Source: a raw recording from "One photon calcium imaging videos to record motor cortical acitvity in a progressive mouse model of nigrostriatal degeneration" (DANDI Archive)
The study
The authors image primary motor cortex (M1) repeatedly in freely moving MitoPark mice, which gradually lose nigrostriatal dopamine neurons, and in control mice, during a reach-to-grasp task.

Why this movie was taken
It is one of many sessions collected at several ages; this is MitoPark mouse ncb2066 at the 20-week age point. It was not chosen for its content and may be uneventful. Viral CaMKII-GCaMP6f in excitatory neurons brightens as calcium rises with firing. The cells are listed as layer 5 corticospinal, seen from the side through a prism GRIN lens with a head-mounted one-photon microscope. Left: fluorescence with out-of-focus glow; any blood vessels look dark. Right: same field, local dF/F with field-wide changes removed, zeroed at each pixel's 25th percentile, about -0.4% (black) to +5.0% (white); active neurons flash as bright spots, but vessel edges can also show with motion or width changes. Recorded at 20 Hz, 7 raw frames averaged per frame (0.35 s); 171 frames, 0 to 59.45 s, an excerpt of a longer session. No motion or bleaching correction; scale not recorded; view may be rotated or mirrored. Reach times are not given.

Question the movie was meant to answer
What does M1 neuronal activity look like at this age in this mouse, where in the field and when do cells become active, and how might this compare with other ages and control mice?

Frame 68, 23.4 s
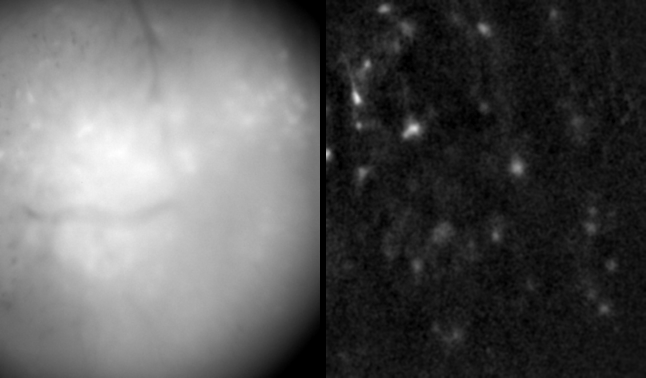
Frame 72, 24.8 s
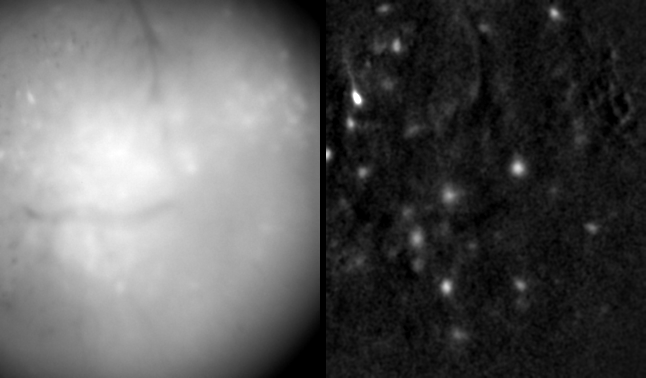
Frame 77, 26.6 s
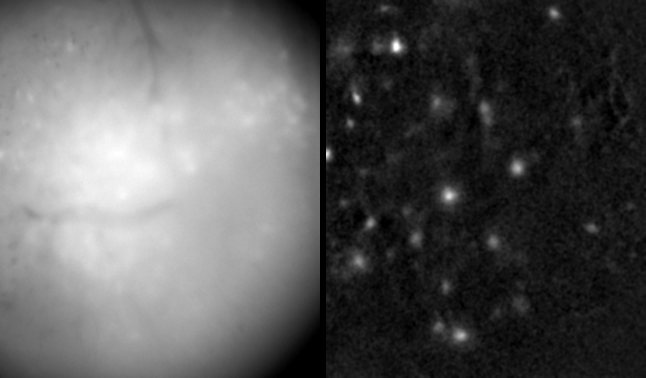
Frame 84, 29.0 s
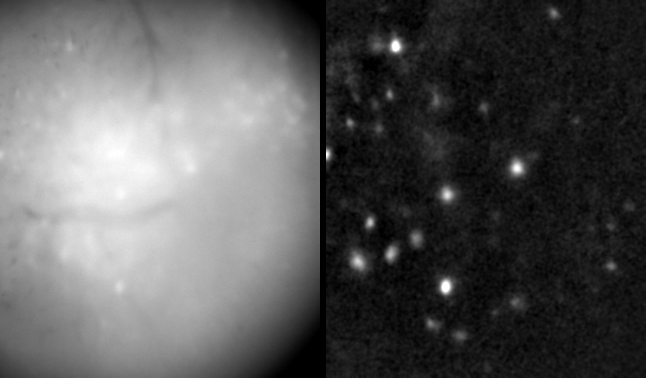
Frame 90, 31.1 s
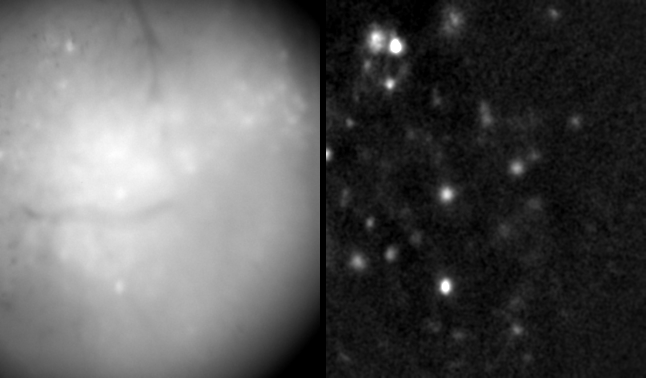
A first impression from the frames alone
The same neuron shows a long bright process in one burst and almost none in a later, equally strong somatic burst. Seen: at 23.4-25.2 s the tapered soma brightens with a long thin process, already plain before the soma saturates. A faint trace of the process still lies along the same line at 28.7-29.0 s, when the soma is weak. At 40.2-40.6 s the same soma, in the same place, is again very bright, but only a short stub shows. Known: in deep pyramidal neurons the dendrite can be invaded by spikes or can generate its own calcium events, and the two compartments can uncouple. Inference: the first burst may have engaged the dendrite and the second mainly the soma, or dendritic inhibition may have differed. A different focal depth or an overlapping neighbour's process could look the same. Mottling shows slight tissue movement in the first burst, so the depth explanation is serious. The notes describe each burst but do not compare them.

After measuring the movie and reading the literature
A neuron's fibre dims in its weaker burst
A brain cell that seemed to light up its thin fibre in one burst but not in an equally strong later one was actually about a third weaker the second time, and its fibre still lit up near the cell body, though more faintly than the weaker burst alone predicts, for a reason this clip cannot settle.

Calcium can spread from a pyramidal neuron's cell body into its dendrite. The first reader saw a tapered cell light a long thin process in one burst and almost none in a later burst of equal strength, and proposed that the dendrite was engaged only once.

Two tests came out against simple answers, and one is missing. The process ratio does not shrink in this cell's small events, so neither burst size nor display clipping is a full account. Of 11 other directions from the cell body, one changes as much as the process does. Focal depth cannot be tested here.

The impression is in the images, but equal strength is not. The change-from-baseline panel clips the first burst heavily and the second slightly. In the plain panel, unclipped there, the soma rises 21.0 and then 14.3 counts. Nor is the process missing: at equal soma signal, frames 69 and 116, the stub reads 5.0 and 3.9 counts, with noise of about 0.4.

A smaller drop survives. The stub carries 0.31-0.35 counts per soma count in three of four events and 0.22 in the fourth, the second large burst. It is lower under four of four background choices, while the middle and far parts depend on that choice. The first burst scaled down still shows the far line faintly; frame 116 does not. The trace at 28.7-29.0 s is broad and probably other tissue light.

The raw-data handling matters. Clipping helped make the bursts look equal. The plain panel avoids that panel's blur subtraction, but it is 8-bit and resized, so the outer process is only one or two grey levels. Averaging seven frames hides timing. The 60 s excerpt holds two large bursts from a session of about 21 minutes, so one odd burst could be chance selection.

The cause is untested. Neighbouring light and a slight focus or position change fit, as does burst-specific dendritic engagement. Static contrast falls 5-6% in three of four regions, yet a small event just before the second burst keeps the high ratio.

Of five other movies, one control mouse has a similar-looking case, but it may be two cells; there is no clean replicate and no link to dopamine loss.

The source passages read make no soma-process comparison. The nearest paper opened leaves room for local amplitude modulation during global events in motor cortex. What is new is one unexplained example. Measuring the stub ratio for every burst of this cell in the full 20 Hz session would show whether it varies.

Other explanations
A. Neighbour light or a second cell, 35%. For: far at frame 66 is about 60% of its peak when soma is about 19%; right flank raised; far rises alone at 82-86; another direction changes as much. Against: stub is narrow and continuous; drop is present with either flank; soma edges agree within about 0.5 px.
B. Focus or position, 30%. For: 5-6% contrast loss in 3 of 4 regions, 0.5 px offset. Against: soma width 5.98 vs 5.88 px at frames 69 and 116; the small event at 107-111, just before b2, keeps a ratio of 0.35+-0.06 although the contrast drift is slow; lateral motion regression does not remove the drop. Depth untested.
C. Burst-specific dendritic engagement or inhibition, 20%. For: b2 ratio lower than in smaller events, so not set by size. Against: stub and mid do light in b2; no dendrite-only event; one deviating event.
D. Amplitude-dependent attenuation, 10%. For: known in layer 5; far falls most. Against: smaller events and b1's decay keep the higher ratio; mid/soma is higher in small events (0.31+-0.11, 0.23+-0.05).
E. Display clipping plus weaker burst alone, as a full account: not supported, since the stub falls short in 5 of 5 fits and the scaled b1 image still shows the far line.

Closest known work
Nearest, passages opened: PMC6821494, motor cortex L2/3 and L5. Same: dendritic transients mostly coincide with global events, and the paper notes its low rate of independent events does not preclude local amplitude modulation during them. Differs: two-photon, resolved branches, head-fixed task, many events.
PMC6974354 (passages opened), V1 layer 5: strong soma-to-tuft coupling, about 40% of somatic events attenuating with amplitude and distance. Differs: two-photon, sparse label, long path; our small events do not show lower proximal ratios.
PMC13252005 (passages opened): same preparation, whole-cell traces only.
PMC13024266 (abstract only): reduced pyramidal excitability in parkinsonian mice.
Left as new: only a single one-photon example in a MitoPark mouse, cause unknown.

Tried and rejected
Right-panel amplitudes (clipped). Ridge screen of 126 cells as a null (neighbours dominate). The 28.7-29.0 s trace as the same process (broad). Lateral motion as sole cause. Dendrite-first timing (far segment contaminated; 0.35 s frames). Control-mouse case as clean replicate (centroid shifts). My own first account, weaker burst plus clipping as nearly sufficient. A size-dependent ratio within the cell.

